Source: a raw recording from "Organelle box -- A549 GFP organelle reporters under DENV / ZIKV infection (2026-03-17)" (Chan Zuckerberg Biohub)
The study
Live A549 human lung adenocarcinoma cells, each well carrying one GFP-tagged organelle marker (NPM1, H2BC21, ACTB, SLC3A2 or G3BP1), were imaged in 3D under dengue virus, Zika virus or no infection. The collection records these organelles and label-free cell structure over time in each condition.

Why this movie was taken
It is one of 9 fields of Zika well D2 with the chromatin marker; dengue (C2) and uninfected (A2) fields share its display settings. Nobody chose it for what it shows, and it may be uneventful. Left: GFP-H2BC21 (chromatin), a maximum projection that may not span the cells' whole depth, gamma 0.7, brightest parts can saturate. Right: one plane of phase reconstructed from brightfield. Five frames, at 0, 6, 12, 18 and 24 h after the first; filming began a few hours after virus was added, exact delay and dose not given. Spinning-disk confocal, 0.353 µm per pixel. No channel shows which cells are infected. Cells can move, divide or detach unseen between frames; bleaching, drift and focus are uncorrected. Fields of one well may overlap and are not independent replicates.

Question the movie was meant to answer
Over 24 h in a Zika-exposed well, what happens, if anything, to the number, shape and chromatin appearance of the nuclei and to the cells in phase?

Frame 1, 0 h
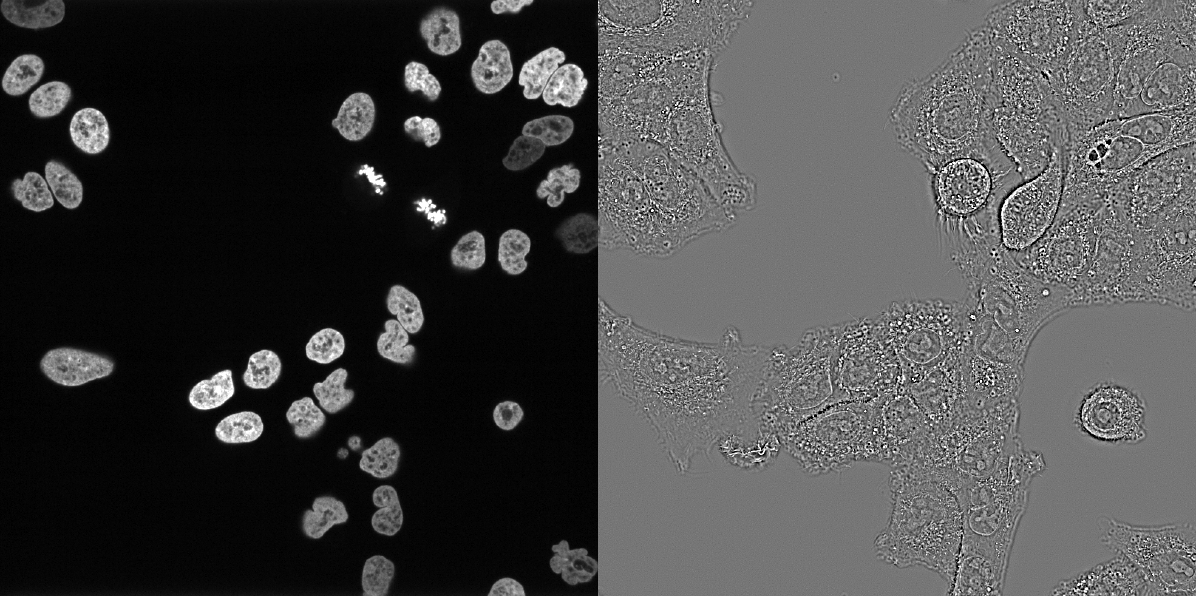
These A549 cells, a lung adenocarcinoma line, grow as spread, motile epithelial islands. GFP-H2BC21 is a core histone built into nucleosomes, so its signal follows DNA packing: diffuse in interphase, intense when chromosomes condense, and absent from nucleoli, which appear as dark holes. Phase adds the cell bodies, as dry-mass contrast. Zika virus copies its RNA on ER membranes in the cytoplasm, but its NS5 protein also accumulates in the nuclei of infected cells [PMC6953166], so a nuclear change could be direct or could follow stress, cell-cycle disturbance or death. In other A549 work, at about one virus per cell, rounding began near 24 h after infection and detachment was complete near 60 h [PMC9431523].

The population is now alive and cycling, with just under 40 nuclei in flat, granular islands separated by bare substrate. Two neighbouring cells are in mitosis: one has rounded up on retraction fibres around a plate-like set of chromosomes, while the other, still teardrop-shaped, holds a similar plate. A close pair of small, compact nuclei above them are probably recent daughters. Several nuclei are lobed, and one has two micronucleus-like bodies beside it; this is common in aneuploid tumour lines and cannot be credited to virus this early. One isolated rounded cell keeps an intact, uncondensed nucleus, so it is not in mitosis; it may be poorly attached or stressed. Nothing here identifies an infected cell.

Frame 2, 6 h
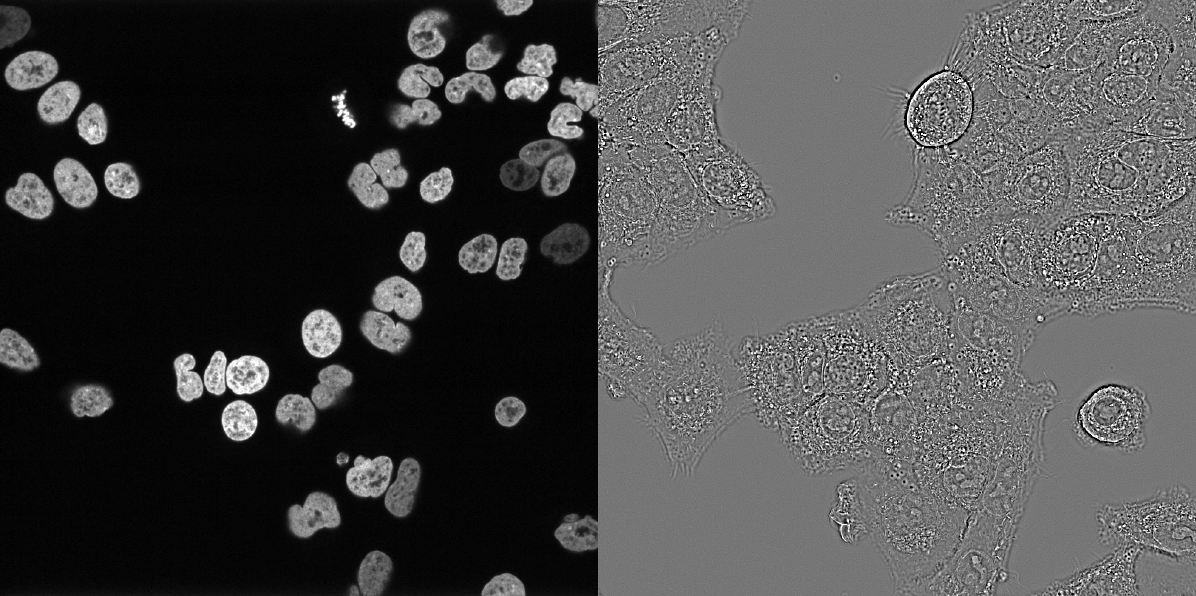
The population is still proliferating, so any virus present has not visibly stopped the cell cycle here. Nuclei have risen from just under 40 to about 46, although migration across the field edge may account for part of that. Both earlier mitotic plates are gone. A closely apposed, lobed pair now lies near the site of the rounded cell's plate and is probably its daughters, re-formed into interphase; the other cell's progeny are less certain. A new cell at the island margin has rounded on retraction fibres with its chromosomes aligned in a plate, so entry into mitosis continues.

In the bright central cluster, two small, narrow nuclei suggest another unseen division. Neighbouring nuclei look rounder and larger, which could reflect growth through interphase or changed cell spreading. One micronucleus-like body remains separate, and the adjacent nucleus carries a bud; whether the second body merged is unknown. The isolated rounded cell persists without condensing its chromatin, arguing against prompt apoptosis. No nuclei look pyknotic or fragmented.

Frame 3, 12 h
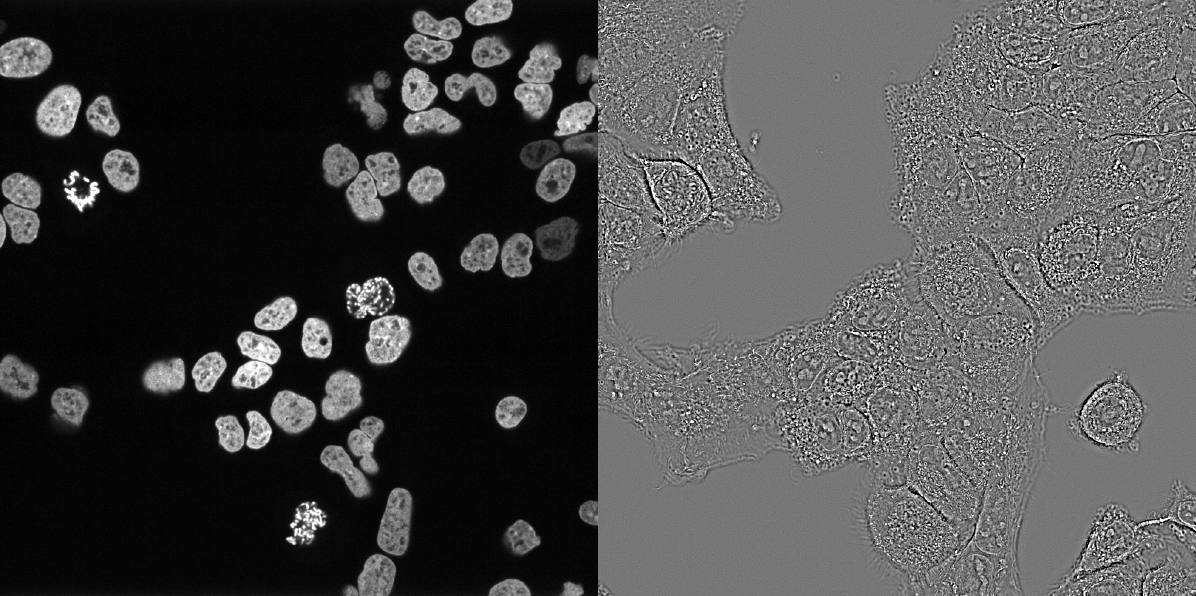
The cells are still dividing, and three are now in early mitosis. One lobed nucleus is in prophase, its chromatin condensed into fine threads within an intact nuclear outline. Two other cells are probably in prometaphase, one with its chromosomes in a ring and one in a loose cluster. Preserved cell bodies favour mitosis over apoptosis. The 6 h plate is gone and that cell has re-spread into the island. At its site lies a dim, irregular nucleus with a small separate body, and a second, similarly dim but smooth nucleus lies farther into the island. These are probably its daughters, which would make this an imperfect division that left one a micronucleus.

In the central cluster, three large round nuclei have been replaced by about three pairs of smaller ones. Their earlier rounding was therefore probably late-interphase growth before division. Nuclei number about 55, up from 46, with migration possibly contributing.

Where the budded nucleus lay there is now a cluster of joined lobes beside an elongated nucleus, probably from faulty chromosome segregation. The separate micronucleus is no longer distinguishable. The isolated rounded cell persists; no clear death or Zika-attributable arrest appears.

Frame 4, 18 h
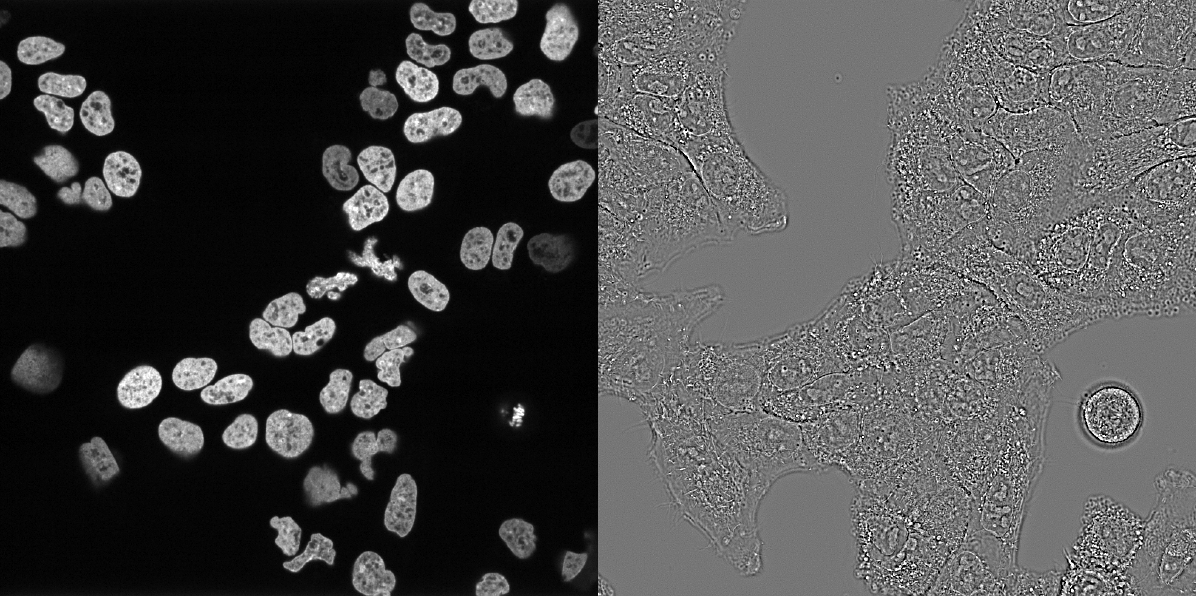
The mitoses seen at 12 h have mostly finished and others have come and gone unseen, so the Zika-exposed population is still dividing. The prometaphase cell low in the island has been replaced by two angular nuclei, probably its daughters. The ring-stage cell's site holds small nuclei, one lobed. Elsewhere two large 12 h nuclei near the island's centre have each given way to a pair. Nuclei now number about 58, only slightly up from 55, so some cells probably left across the field edge.

Near the former prophase nucleus lie two dense, crumpled chromatin masses in flattened cells, one with a small fragment beside it. They are probably that nucleus's daughters, since the large nucleus next to it already has a pair of its own. The masses carry nearly equal histone signal, much like nearby interphase nuclei, which argues against a grossly unequal split; the nuclei may still be re-forming, or may have reassembled badly. The joined-lobe nucleus persists, and the elongated one beside it is probably now the blurred nucleus with small buds.

The isolated cell has finally changed: it is smoothly spherical, its chromatin condensed into a short jagged bar like a plate, with a little material lying off it. That form and the unblebbed outline strongly favour mitosis, perhaps with unaligned chromosomes, though early death is not excluded. Elsewhere cells stay flat and advance over bare substrate, without widespread damage.

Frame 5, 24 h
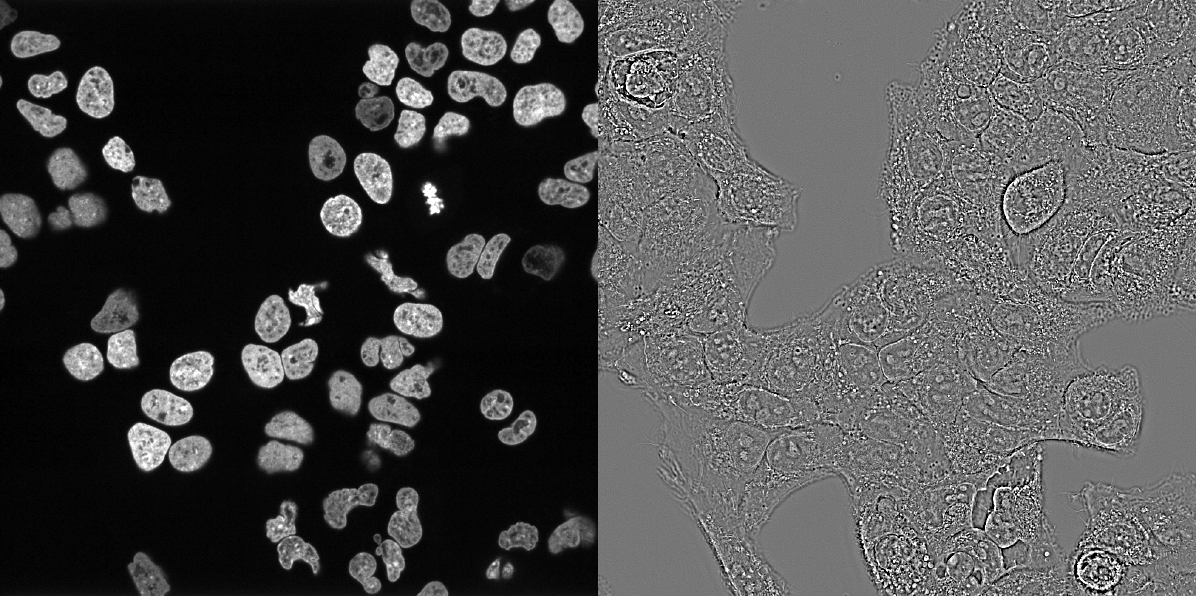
The population keeps growing, but individual cells now contract out of the sheet, a change not seen earlier. In the island across the gap one cell has drawn in around its small nucleus, leaving a phase-clear crescent against its neighbours; in the lower sheet clear spaces have opened beside retracted and rounded cells. A dense rounded cell near the lower margin holds two small chromatin pieces, dimmer than a mitotic plate and with no cleavage furrow, so early death is somewhat likelier than late mitosis. Similar contracted cells with clear spaces appear at this time in other Zika fields of this well and not in two uninfected fields. This could be early viral damage, but no signal marks infection and the wells are single.

Division continues. The isolated cell's chromatin has been replaced by two small interphase-like nuclei in a spread body touching the island, so it was almost certainly in mitosis; no boundary shows between them, so completed cytokinesis is unproven. The large round nucleus in the lower island is now a flat-faced pair, probably daughters, and another cell has partly rounded around condensed chromosomes. Nuclei number roughly 70, up from about 58, migration included.

The two crumpled chromatin masses have moved apart, to roughly 30 µm, but remain dense and misshapen. Ordinary decondensation takes an hour or two, so faulty nuclear reassembly or distortion is likelier, possibly with segregation errors. Other lobed nuclei persist; uninfected fields have lobed nuclei and micronuclei too.

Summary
These A549 cells are spread, motile epithelial cells that round up to divide and then re-spread. GFP-H2BC21 follows their DNA packing through that cycle. Zika copies its RNA in the cytoplasm, though its NS5 protein also enters nuclei [PMC6953166], so nuclear effects could be direct or indirect. The population kept cycling: chromosome plates stood in two cells at 0 h and one at 6 h. At 12 h one cell was in prophase and two probably in prometaphase. Large round nuclei in the central cluster gave way to smaller pairs between 6 and 12 h. Nuclei rose from just under 40 to about 46, 55, 58 and 70, with migration contributing, while the islands spread and merged over bare substrate. An isolated rounded cell kept an interphase nucleus through 12 h and condensed its chromatin by 18 h; by 24 h two nuclei lay in spread cytoplasm joined to the island. Some divisions were probably faulty, leaving a micronucleus at 12 h and crumpled chromatin at 18 and 24 h. At 24 h a few cells had contracted, opening clear spaces in two islands, and one dense rounded cell was possibly dying.

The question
The movie answers the descriptive question partly. Nuclear number rose about 1.8-fold in 24 h. Two uninfected fields rose about 2.1- to 2.2-fold, and A549 cells elsewhere divide about every 21 h [PMC4964947], so there is no general arrest; with migration and different starting densities a modest slowing cannot be judged. Most nuclei kept ordinary interphase chromatin with clear nucleolar holes. Lobed nuclei and micronuclei were present from 0 h and occur in uninfected cells too; the drawn-out crumpled masses appeared only at 18 and 24 h and had no close match in those controls. In phase, cells stayed mostly flat and granular, without widespread detachment or lysis, until scattered cells contracted at 24 h. Three other Zika fields of the same well show similar contraction with clear spaces at 24 h and two uninfected fields do not, although one control has a few compact cells at a margin. The timing fits early Zika rounding in A549 cells, which elsewhere begins near 24 h after infection [PMC9431523], so early damage is a reasonable guess. It is not shown: no infected cell is identifiable, dose and exact timing are unknown, and each condition is one well whose fields may overlap.

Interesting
1. At least two 12 h mitoses, and probably the 6 h one, may have left abnormal daughters. Near the prophase cell, crumpled chromatin persisted from 18 to 24 h, yet its two masses carried nearly equal histone signal, pointing to poor nuclear reassembly or distortion more than grossly unequal segregation. Zika raises mitotic errors in neural progenitors [PMC5180086]; whether it did here is unknown. Persistence is clear, parentage moderately sure. Five-minute imaging with lamin and centromere markers, plus Zika staining in infected and control wells, would test it.

2. The isolated cell stayed rounded in interphase for at least 12 h, then entered mitosis. That wait fits within an ordinary A549 cycle, so no delay need be invoked, and poor spreading did not block mitotic entry. Mitosis is fairly sure; cytokinesis is not, because no boundary separates the two nuclei at 24 h. A membrane marker with a FUCCI cell-cycle reporter would test both.

3. Two micronucleus-like bodies at 0 h became one beside a budded nucleus at 6 h, then joined lobes nearby from 12 h. Reincorporation during division is possible, but identity is uncertain. Frequent 3D tracking with lamin and cGAS markers would distinguish reincorporation, rupture and movement out of view.

